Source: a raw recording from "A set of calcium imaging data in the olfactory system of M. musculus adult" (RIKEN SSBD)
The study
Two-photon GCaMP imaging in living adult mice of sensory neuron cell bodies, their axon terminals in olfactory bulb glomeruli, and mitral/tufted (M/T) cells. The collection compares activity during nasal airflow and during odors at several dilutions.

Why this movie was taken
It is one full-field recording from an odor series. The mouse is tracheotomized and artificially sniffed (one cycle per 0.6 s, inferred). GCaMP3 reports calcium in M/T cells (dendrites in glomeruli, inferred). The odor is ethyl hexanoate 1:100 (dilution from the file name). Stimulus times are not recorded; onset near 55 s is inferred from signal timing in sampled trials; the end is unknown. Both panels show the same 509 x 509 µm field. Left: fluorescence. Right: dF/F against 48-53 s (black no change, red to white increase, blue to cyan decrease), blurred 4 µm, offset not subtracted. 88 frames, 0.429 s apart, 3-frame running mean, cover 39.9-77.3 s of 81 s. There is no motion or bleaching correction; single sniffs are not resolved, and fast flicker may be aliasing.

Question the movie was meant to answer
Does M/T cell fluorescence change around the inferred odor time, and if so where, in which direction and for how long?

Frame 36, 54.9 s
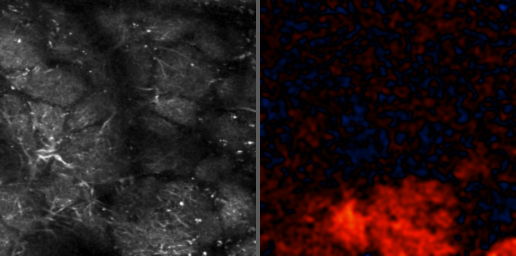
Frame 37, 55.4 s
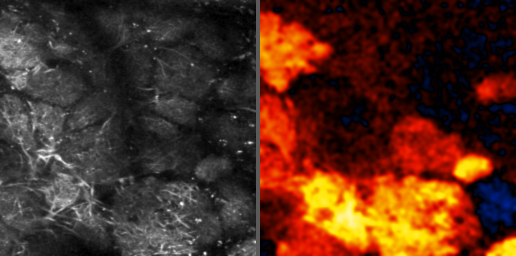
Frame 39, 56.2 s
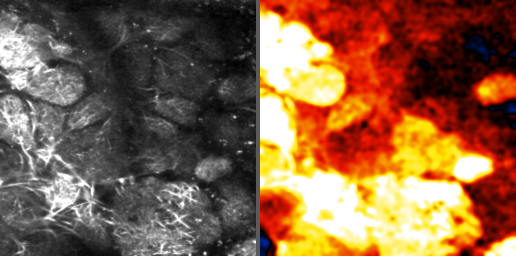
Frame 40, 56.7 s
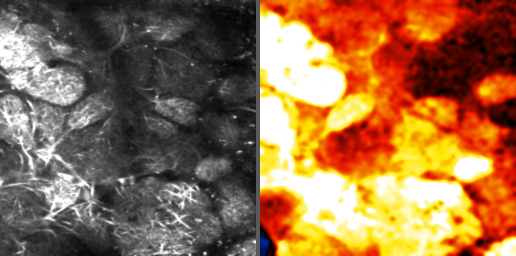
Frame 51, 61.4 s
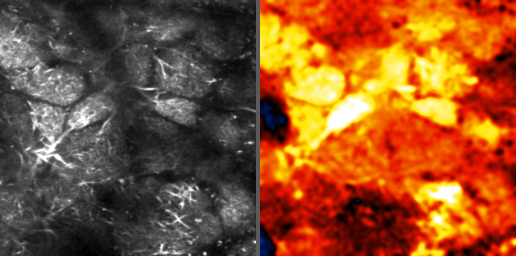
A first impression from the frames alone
Early responders fire twice, and the fastest to collapse are the last to return. In the frames, these outputs are all strongly excited by about 56 s, then lose calcium at different rates: the left edge fastest, the unit below the trunks next, the top-left slowest. A second activation follows in reverse order: top-left near 73 s, below the trunks by 74-76 s, left edge still rising at 77 s. Strong odors are known to drive sensory neurons into depolarization block. Inference: the most sensitive inputs are silenced first and recover only when odor falls below a lower level, so return order could rank receptor sensitivity. Rebound from circuit inhibition could give similar timing.

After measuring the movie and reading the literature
Three glomeruli fire twice, in reversed order
In one mouse smelling a strong fruity odor, three olfactory bulb units fire, fade at different speeds, and fire again in the reverse order after the odor seems to end, in 3 of 3 recordings of the same field; this is not a clear rule for all the units that fire twice, and its cause was not tested.

The tests that would decide the cause could not be run: there is no imaging of sensory axons, no dilution series and no odor record. What follows is what can be seen.

Mitral and tufted cells carry the bulb's output, and their dendrites in each glomerulus follow one receptor type. Three glomeruli respond strongly to ethyl hexanoate at 1:100. The left-edge one loses half its response in 0.7 s, the one below the trunks in 1.8 s, the top-left one in 3.6 s. Each then fires again, half-way at 74.6, 72.6 and 70.2 s respectively. The same two orders hold in 3 of 3 recordings, all from one mouse and one field. Drift is at most 0.6 pixel, few pixels saturate, and further averaging leaves the order unchanged.

Steadily responding glomeruli drop at about 68.5 s in all three movies. This inferred odor offset comes before the named units' second responses, which are therefore OFF responses. The first reader did not note this.

The wider claim fails its count. Over seven rebounding units, 15 to 18 of 21 pairs are in reversed order, but the correlation is not significant (rho -0.68, exact p=0.11). Subtracting the dark central column leaves 10 to 15 of 21 and rho -0.21, with a near tie between two named units in one movie. The bottom-centre unit collapses fast and returns first in every movie. Peak size predicts return about as well as collapse speed does. All seven rebounding units are among the first 11 of 19 to respond, yet four of those 11 do not clearly rebound, and onset does not rank return.

Two causes remain about equally likely. Peripheral silencing, relieved as odor clears, fits the seconds-long stagger and the larger, earlier returns of the left-edge and below-trunk units from file 7 to 9, if file number is trial order. Against it, the top-left unit first dips at offset and then rises, in all three movies, while neighbours change together. That looks like release from circuit inhibition, which the nearest paper favours (PMC13066794). That paper already shows post-odor glomerular activity in mice; other papers show stronger odor makes input adapt (PMC8059884). What is left as new is the repeatable reversed order of three glomeruli.

The source paper could not be read, and its Figure S4 may show these traces. The deciding experiment is to image sensory axons of the same glomeruli across dilutions with odor recorded at the nose.

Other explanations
1. Release of, or rebound from, bulb inhibition at odor offset, about 40%. For: at 67-68.7 s several units change together (right-of-centre and triangular units bump up, bottom-centre steps up, TL dips); three or four other glomeruli sit about 10-30% below baseline while rebounders rise; the mouse OFF-response paper favours release of inhibition and argues sensory adaptation alone cannot explain it (PMC13066794). Against: it would need delays up to about 5 s and ramps over 4 s, different in each glomerulus. Not tested.

2. Both together, or sensory-neuron OFF responses, about 15%. For: TL's dip then rise looks like two processes. Against: nothing here separates them.

3. Artefact, under 5% for the second activations themselves. Three-frame averaging blurs timing by about 0.4 s; the stagger is 2 s or more between most units, and a further 3-frame average leaves the three-unit order unchanged. Display gamma was undone; drift is <=0.6 px and saturation <1%. Scattered light does affect the ranking of the other units: background subtraction changes their decay times and removes the general relation.

4. A second puff or airflow change near 68 s is not excluded, as stimulus times are missing. A second puff should re-excite the sustained units, which instead fall.

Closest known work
Nearest: PMC13066794 (opened, passages), post-odor activity in mouse mitral/tufted glomeruli. Same: glomeruli activate or fall below baseline after odor ends, for seconds; it mentions ON excitation turning to OFF activation. Differs: ON and OFF sets nearly exclusive; the passages read have no ranking of return by collapse speed.

- PMC8059884 (opened, passages): same, glutamate input adapts more at high concentration and calcium follows input; differs, short odor and no ordered return in the passages read.
- PMC11908152 (opened, passages): same, sensitive output glomeruli lose most at high concentration, explained by inhibition; differs, says its decrease is not rapid adaptation.
- PMC3578271 (opened, passages): same, OFF responses tied to offset (2% of glomerular regions); differs, juxtaglomerular cells, no ordering in the passages read.
- PMC6397952 (opened, passages): same, cells signalling concentration decrements; differs, single-sniff spikes.
- PMC4585128 (opened, passages): same, peripheral habituation after 30 s odor; differs, no rebound in the passages read.

Left as new: only the repeatable reversed order of three glomeruli that fire both during and after a strong odor. Sensory depolarization block (Ghatpande and Reisert, seen only as a reference) is recalled, not tested.

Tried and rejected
- General rule "fast collapse, late return": exact p=0.11 over seven units, and rho -0.21 after background subtraction. Not kept.
- Post hoc omission of the bottom-centre unit (rho -0.89): reported, not relied on. In background-subtracted data the same omission gives -0.66.
- 8-px superpixels: rho -0.51, -0.22, -0.08 in _7, _8, _9 (-0.76, -0.48, -0.32 without the bottom-centre region). Pixels are not independent; the relation weakens from file to file.
- Peak size predicts return half-time at least as well as collapse speed over seven units (rho 0.79, p=0.036), a competing correlate.
- Onset latency as a predictor of return: none.
- The +0.1 return threshold gave false early returns for two units in _9, so half-times were used.
- Drift, saturation, averaging as the cause of the second activation: rejected. A dark strip below BT partly mirrors BT, so some light spreads.
- A first trace script failed and was redone. Ten literature searches found no ordered return of this kind.

